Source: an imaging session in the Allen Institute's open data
# A motor cortex neuron wins water by changing when it fires

Before the task began, one excitatory neuron in this mouse's motor cortex was already bursting about eight times a minute. Then its activity was made to pull a water spout towards the mouth. A quarter of an hour later the mouse was in a streak of 28 straight rewards, and the neuron, after a dip, was again bursting about eight times a minute. What had changed most was timing. Bursts that once came at scattered moments now typically began about half a second after the signal to start.

The neuron partly found this timing, lost it for several minutes, and then found it more firmly. The second time, one of the 22 other recorded cells changed with it, although that cell had no control over the spout. And while the mouse drank, most activity in the recorded population stopped until the last lick. All of this comes from one 20-minute session in one animal.

## The circuit and the task

The cells lie 125 µm deep in primary motor cortex, in upper layer 2/3, within a field about 0.8 mm across. Excitatory neurons in this layer connect to each other, receive input from sensory cortex and thalamus, and drive the deeper cells that send commands out of the cortex. In this six-month-old female, head-fixed under a two-photon microscope, they carried the slow calcium indicator GCaMP6s. Activity is given as ΔF/F, where 1.0 means a doubling of baseline brightness. The experimenter picked the 23 cells, and they were far from equally active: seven produced 69% of all calcium events, meaning rapid rises of at least 0.5 ΔF/F.

One cell, the conditioned neuron, controlled the spout. Each trial started with the spout withdrawing, followed 0.18 s later by a tone. The further the neuron's brightness rose above a threshold, the faster the spout stepped back in. If it covered 6 mm within 10 s, a lick released water. The spout's speed followed this cell closely (correlation 0.92) and no other (0.29 at most). The next trial could not begin until the neuron was quiet, and five times its untimely bursts held up the task for 6 to 23 s.

Other work, in which conditioned neurons are chosen for being active already, shows that mice learn this task within tens of trials, and that the conditioned neuron changes more than most cells around it (Daie and colleagues, bioRxiv 2026, PMC12991118). This mouse earned water on 85 of 99 completed trials. Brief losses of the imaging signal spoiled four trials, two of them misses, and these are left out of the timings. About three minutes of recording beforehand show the same cells without a task, which is called rest here.

## Control came, went and came back

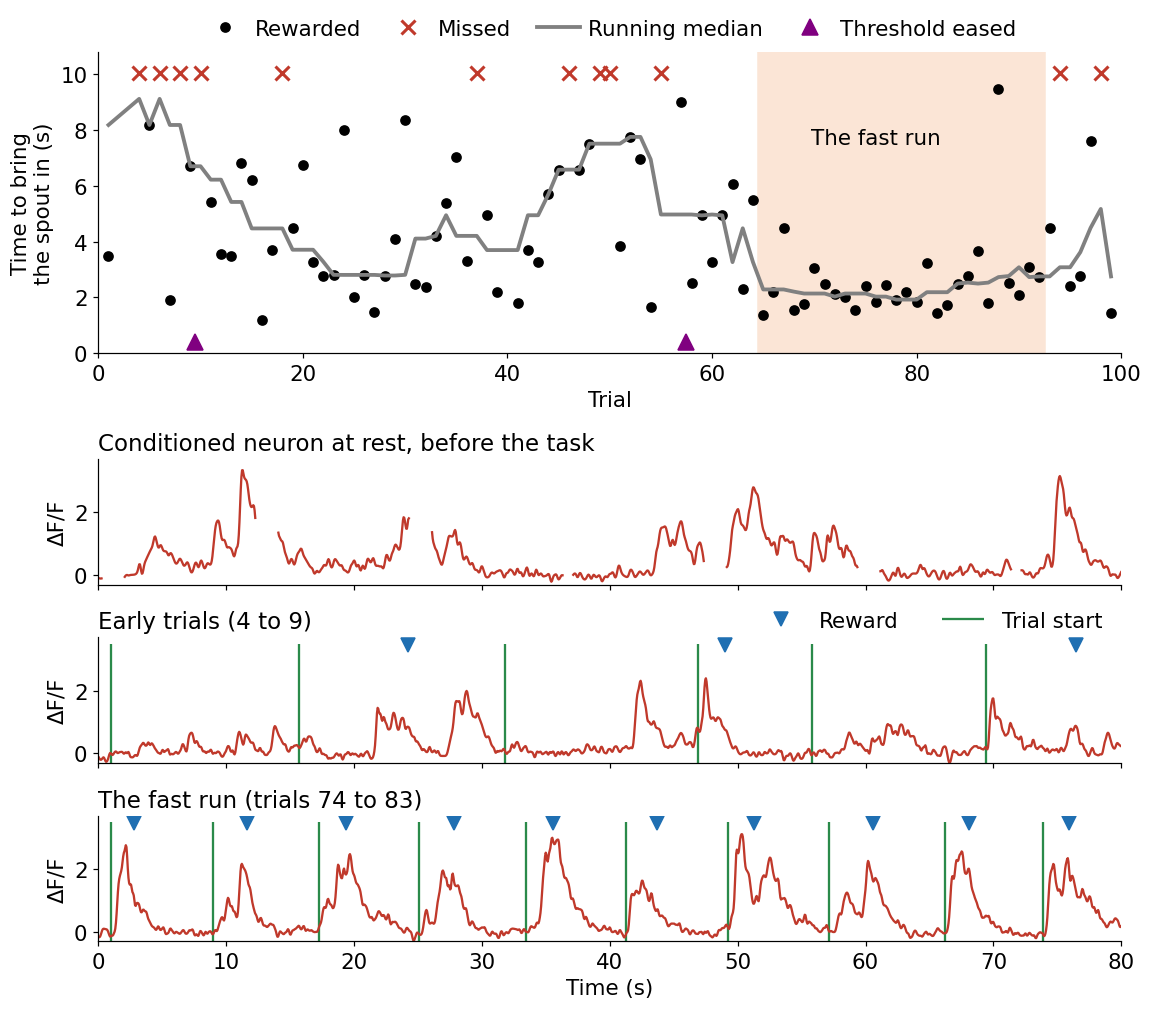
The upper panel shows how long the neuron took to bring the spout in. With misses counted as 10 s, the median was 6.5 s over the first 20 trials and 3.3 s over trials 21 to 43. Then the gain vanished, and trials 44 to 64 took 6.3 s. From trial 65 to trial 92 the neuron succeeded every time, in a median of 2.2 s. In this fast run, which lasted four and a half minutes, the mouse collected 6.3 rewards a minute, against 2.9 at the outset. Two of the last seven trials were misses again.

These stretches were marked out after the fact. The late speeding is much sharper than shuffled trial orders produce, while the earlier rise and fall is less certain.

The experimenter lowered the threshold by 10% near trial 10 and by 6% near trial 58, but the pattern belongs to the neuron. Under one fixed threshold, and allowing for slow dimming, its activity would have given 5.9, 3.1, 6.4 and 2.0 s for the same four stretches. The pauses between trials were a little shorter in the run, but trials that followed similarly short pauses still took 5.6 s before it and 2.4 s within it. The second easing may nevertheless have helped the mouse find its solution.

A skill that comes and goes within minutes is hard to explain by steadily strengthening synapses alone. More probably the circuit could enter a state that suited the task, and did not always stay in it.

## The neuron gained timing more than activity

The lower traces show the conditioned neuron at rest, early in the task and in the fast run. It produced large bursts 7.7 times a minute at rest, 5.6 times a minute over the first 64 trials and 8.3 times a minute in the run. Its mean ΔF/F in those periods was 0.50, 0.40 and 0.56. So the run was an increase over the earlier trials, to about the resting level. That match hides a real gain, because the mouse spent a third of the run drinking, when the neuron was nearly silent. Outside drinking it burst about 11 times a minute. Yet each trial and its pause held about as many bursts as before, 1.4 against 1.3, and the bursts grew only modestly, from a median peak of 1.8 to 2.0.

Timing changed far more. The median delay from the tone to the neuron's first substantial rise was 3.2 s in the first 20 trials and 0.5 s in the run. Its mean activity in the first three seconds of a trial doubled, from 0.47 before the run to 1.02 within it. Activity at all other times stayed about the same, at 0.39 and 0.34.

A cell this active earns water by accident. Had trials begun at random quiet moments during rest, its spontaneous bursts would have won about 46% of them at the easiest threshold, allowing for its later dimming. But only 7% would have been won within three seconds, compared with 22 of 28 trials in the run. In the first 20 trials, real starts gave the neuron only an uncertain advantage over random ones. In the run the advantage was clear, at 2.0 s against 3.4 s. Success rate alone therefore overstates early control.

The likely mechanism is that an input marking the start of the trial came to trigger, more reliably, a burst the cell could already produce. The neuron responded to the start, rising by more than 0.3 ΔF/F, on 41% of trials before the run and on 86% within it. The trigger could be the tone, the sound or touch of the withdrawing spout, or the mouse's own reaction to them.

## One other cell made the same change

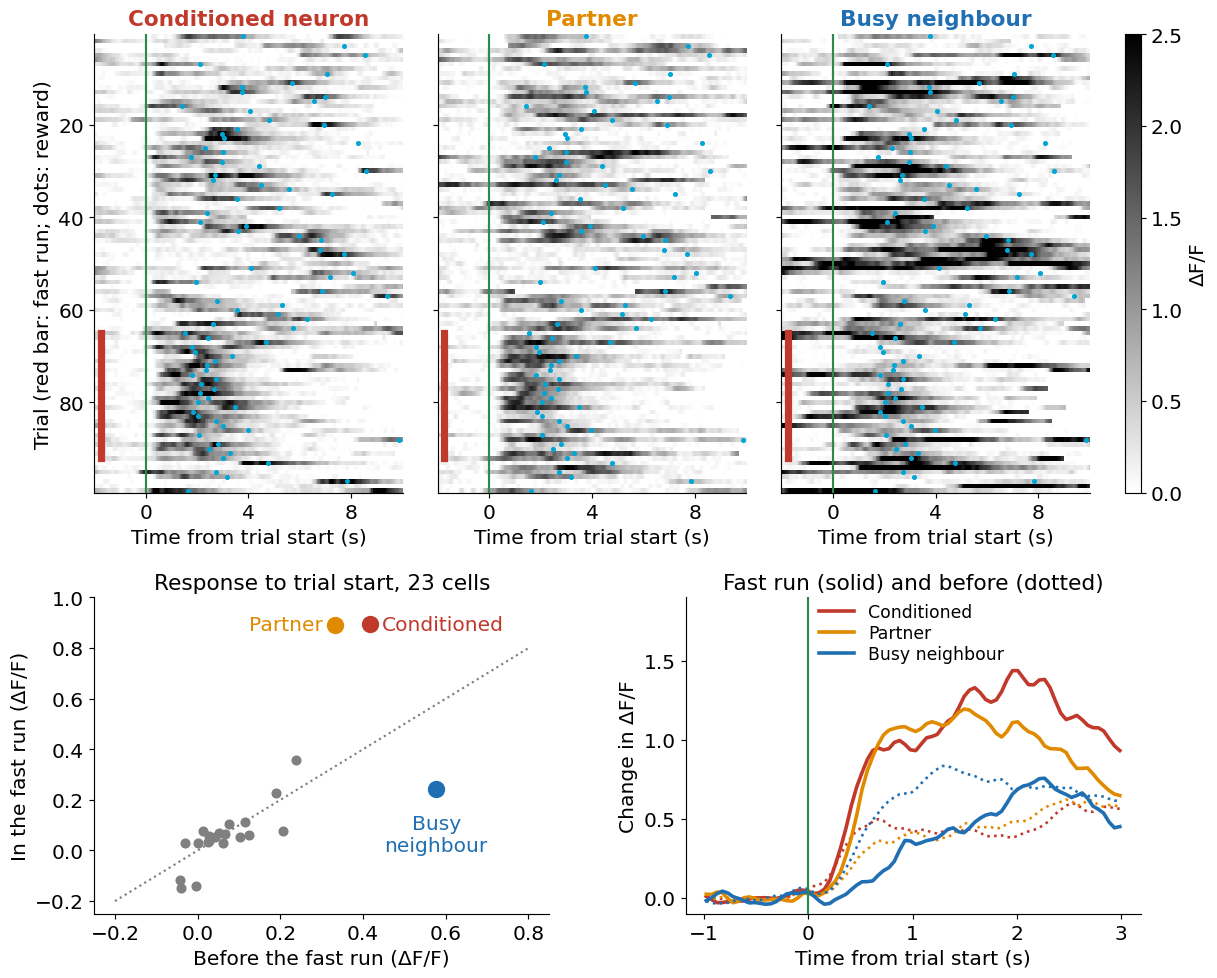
Five cells, including the conditioned neuron, responded substantially in the first second and a half of a trial, by 0.2 ΔF/F or more on average. Only two cells of the 23, both among the seven highly active ones, clearly increased that response in the fast run. The conditioned neuron went from 0.42 to 0.89. A second cell, called the partner here, went from 0.33 to 0.89. No other cell gained more than 0.12. The same two stand out when the first third of the session is simply compared with the last third.

The partner's gain was at least as large as that of the cell being rewarded, and its overall activity barely changed. Its mean was 0.42 in the first 20 trials and 0.44 in the run. In the run both cells reached half their peak 0.5 s after the spout began to withdraw. Another highly active cell, called the busy neighbour, needed 1.2 s. It had been the strongest early responder of all, and its response fell from 0.58 to 0.24, though that fall is statistically weak.

A general rise in excitability or background glow does not fit, because the quiet cells rose by 0.03 at trial start both before and during the run. Nor is the partner a second view of the conditioned neuron. It burst strongly on 6 of 12 missed trials while the conditioned neuron stayed weak.

The two were loosely joined. The partner showed little sign of the first improvement, when the conditioned neuron's response rose from 0.30 to 0.58 and its own only from 0.32 to 0.37. Before the run, a large response in one tended to go with a large response in the other (correlation 0.32). Within the run, when both responded on most trials, it no longer did (−0.33, not significant).

Each cell could fire without the other, so neither simply follows the other. A plausible guess is a shared input that reaches a subset of cells. Reward cannot tell the brain which of several co-active cells earned it, so bystanders may be reinforced too. The selectivity agrees with the sparse changes reported by Daie and colleagues, who also found altered local connections after learning. They placed the conditioned neuron's gain mainly in the last second before reward. Here it appeared within a second of the start, although in two-second trials those periods nearly meet.

## The closest companion at rest was not recruited

One might expect the recruited cell to be the one that had fired most with the conditioned neuron beforehand. But at rest the conditioned neuron's closest companion was a different cell, with a correlation of 0.53, where the typical pair of cells was near zero. That companion gained nothing at trial start, going from 0.12 to 0.06, and in the run its correlation with the conditioned neuron was only 0.24.

The partner went the other way, from 0.16 at rest to 0.43 in the run. Most of this exchange came with the task itself rather than with better performance. Before the run the companion was already down to 0.25, and the partner, at 0.34, was already the cell most closely matched to the conditioned neuron.

Rest was too short to show that the partner had been a stranger. Its correlation was zero in the first half of rest and 0.6 in the second, on the strength of one shared bout, whereas the companion's stayed near 0.5 in both. Shared timing to the trial also creates correlation without any change in wiring. A cautious reading is that the conditioned neuron belongs to more than one group of cells. One input may recruit it with its companion at rest, and another with the partner when a trial begins.

## When control failed, other cells kept firing

A miss might mean that the cortex had gone idle. The other 22 cells argue against that. They produced 3.5 events per cell per minute during misses and 4.6 during successful trials, a modest and uncertain drop. The busy neighbour hardly distinguished the two, at 15 and 18 events a minute, while the conditioned neuron, whose silence is what makes a miss, fell from 22 to 3.

The deepest lapse, three misses and two slow successes in trials 46 to 50, lasted 74 s. It appears in the figure above as a pale band for two cells and a dark band for the third. The conditioned neuron's mean activity dropped to 0.21, from 0.45 in the remainder of the session, and the partner's to 0.10 from 0.43. The busy neighbour rose to 1.51 from 0.62, and a usually sparse cell to 0.94 from 0.21. The mouse still wanted water: through the slow middle stretch it licked 0.09 s after the spout arrived, just as promptly as in the run.

The lapse thus looks like a change in which cells were active. A guess is that the mouse had shifted its posture or strategy, bringing in a group that excluded the conditioned neuron. The pattern somewhat resembled rest, but no more than a few other stretches of the session did. A loss of focus is unlikely, since the brain sat just under 1 µm from its usual depth, less than it moved at a typical reward.

One result goes against a simple lasting state. The other cells' activity in the three seconds before a trial did not predict how fast that trial would be. Daie and colleagues give cells active before the trial a central role in learning, and this small sample may not include them.

## Drinking quiets the population until the last lick

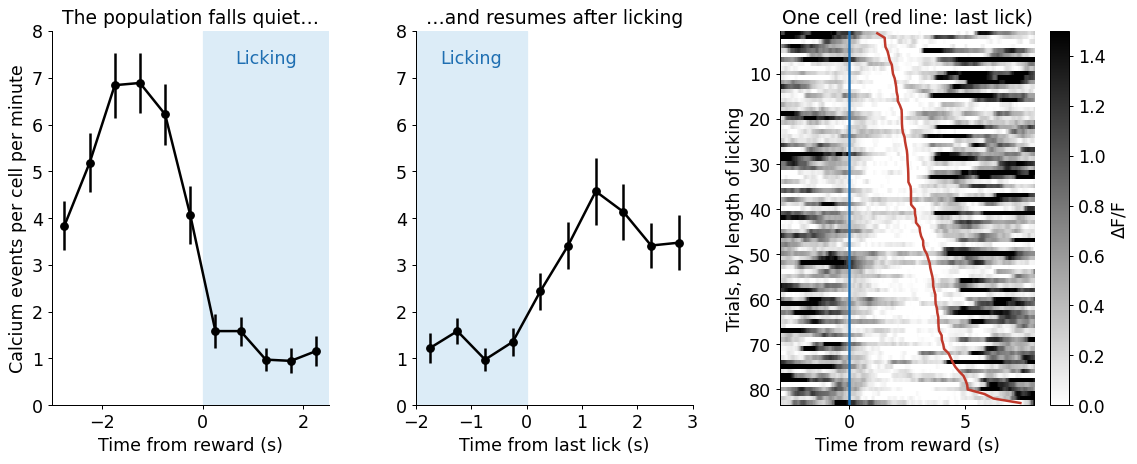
The population was most active one to two seconds before reward, at about seven events per cell per minute. Once the mouse was licking, the rate fell to 1.2, less than a third of the 4.1 seen when it was not. At least ten of the 23 cells were reliably less active during licking, including the conditioned neuron, the partner and the busy neighbour. Only one was reliably more active, at 3.6 events a minute against 1.4.

Licking lasted from 1.2 to 7.4 s, which separates drinking from the mere passage of time. Between 2.5 and 5 s after reward, cells produced 1.3 events a minute if the mouse was still licking and 3.8 if it had finished. Fatigue after a burst, or a brief signal at reward, would not follow the tongue in this way. Nor would the blue light that the rig commanded from 2.2 s after each reward, and the same contrast held during it. The quiet cells kept their usual brightness during licking, so the population had not simply slipped out of focus.

The cell in the right panel shows the contrast most sharply. It produced 0.8 events a minute during licking and 13 a minute in the pause that followed. It came back on in 62 of 83 pauses, typically one second after the last lick. The link was loose, with a wait of about 1.7 s after short bouts and 0.4 s after long ones, so time since reward probably mattered too. Two other cells also rose reliably when licking ended. The conditioned neuron showed no such rebound, which suited a task that demanded its silence before the next trial.

Licking is known to be represented in a tongue and jaw region of mouse motor cortex (Neuron 2019, PMC6859494). The cells here probably serve something else, perhaps limb or postural adjustments that stop while the mouse drinks. They may lose their excitatory drive then, or be actively inhibited. Calcium signals from excitatory cells cannot distinguish the two.

## The neuron can burst without the brain moving

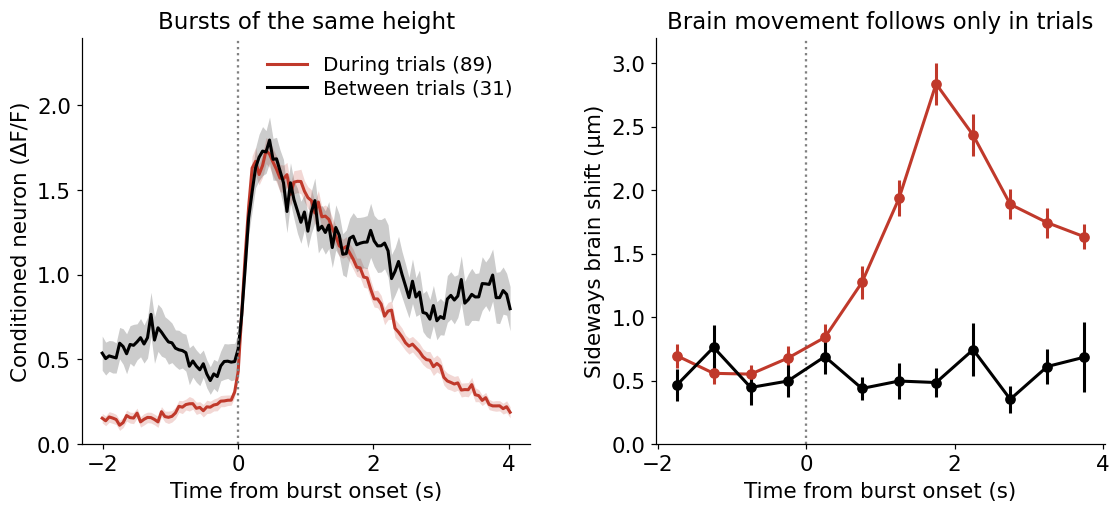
A mouse could in principle brighten a cell by straining and shifting its brain under the microscope. Bursts during trials were indeed followed by a shift, averaging 1.9 µm sideways and 1.5 µm in depth. But the shift peaked nearly two seconds after the burst began, at about the time of reward, long after the burst had reached its height.

Bursts between trials provide a test, because they did not move the spout. These 31 bursts were as tall as the 89 during trials, with median peaks of 1.8 and 1.9, although they often rode on earlier activity. The average sideways shift after them was under 0.1 µm, with only a slight shift in depth.

The bursts are therefore very unlikely to be made by motion, and they do not compel the movement seen in trials. That movement probably comes from the mouse reaching for the approaching spout and licking. This does not show control without movement, since a small paw or whisker action might leave the brain still.

## What the session suggests

In this mouse, good performance meant that an already active neuron fired promptly after a signal, together with one other recorded cell, while most of the recorded cells kept their old response. The arrangement was selective and also fragile. Whether synapses in motor cortex changed, or the mouse rediscovered an action that happens to engage these two cells, remains open.

Pupil, body movements and distances between cells were not available, and the mouse sat in a tube and did not run. Arousal may therefore contribute to both the lapse and the run. The blue light, logged as photostimulation, was commanded in every pause and was scaled to the previous trial's length, so it was shorter in the run, at 1.4 s against 2.1 s. Its onset left no mark on the recorded brightness, and the records do not say whether it shone or which cells it was meant to affect. The mouse's earlier training is unknown too, so the speed of these changes may reflect practice with other neurons on other days.

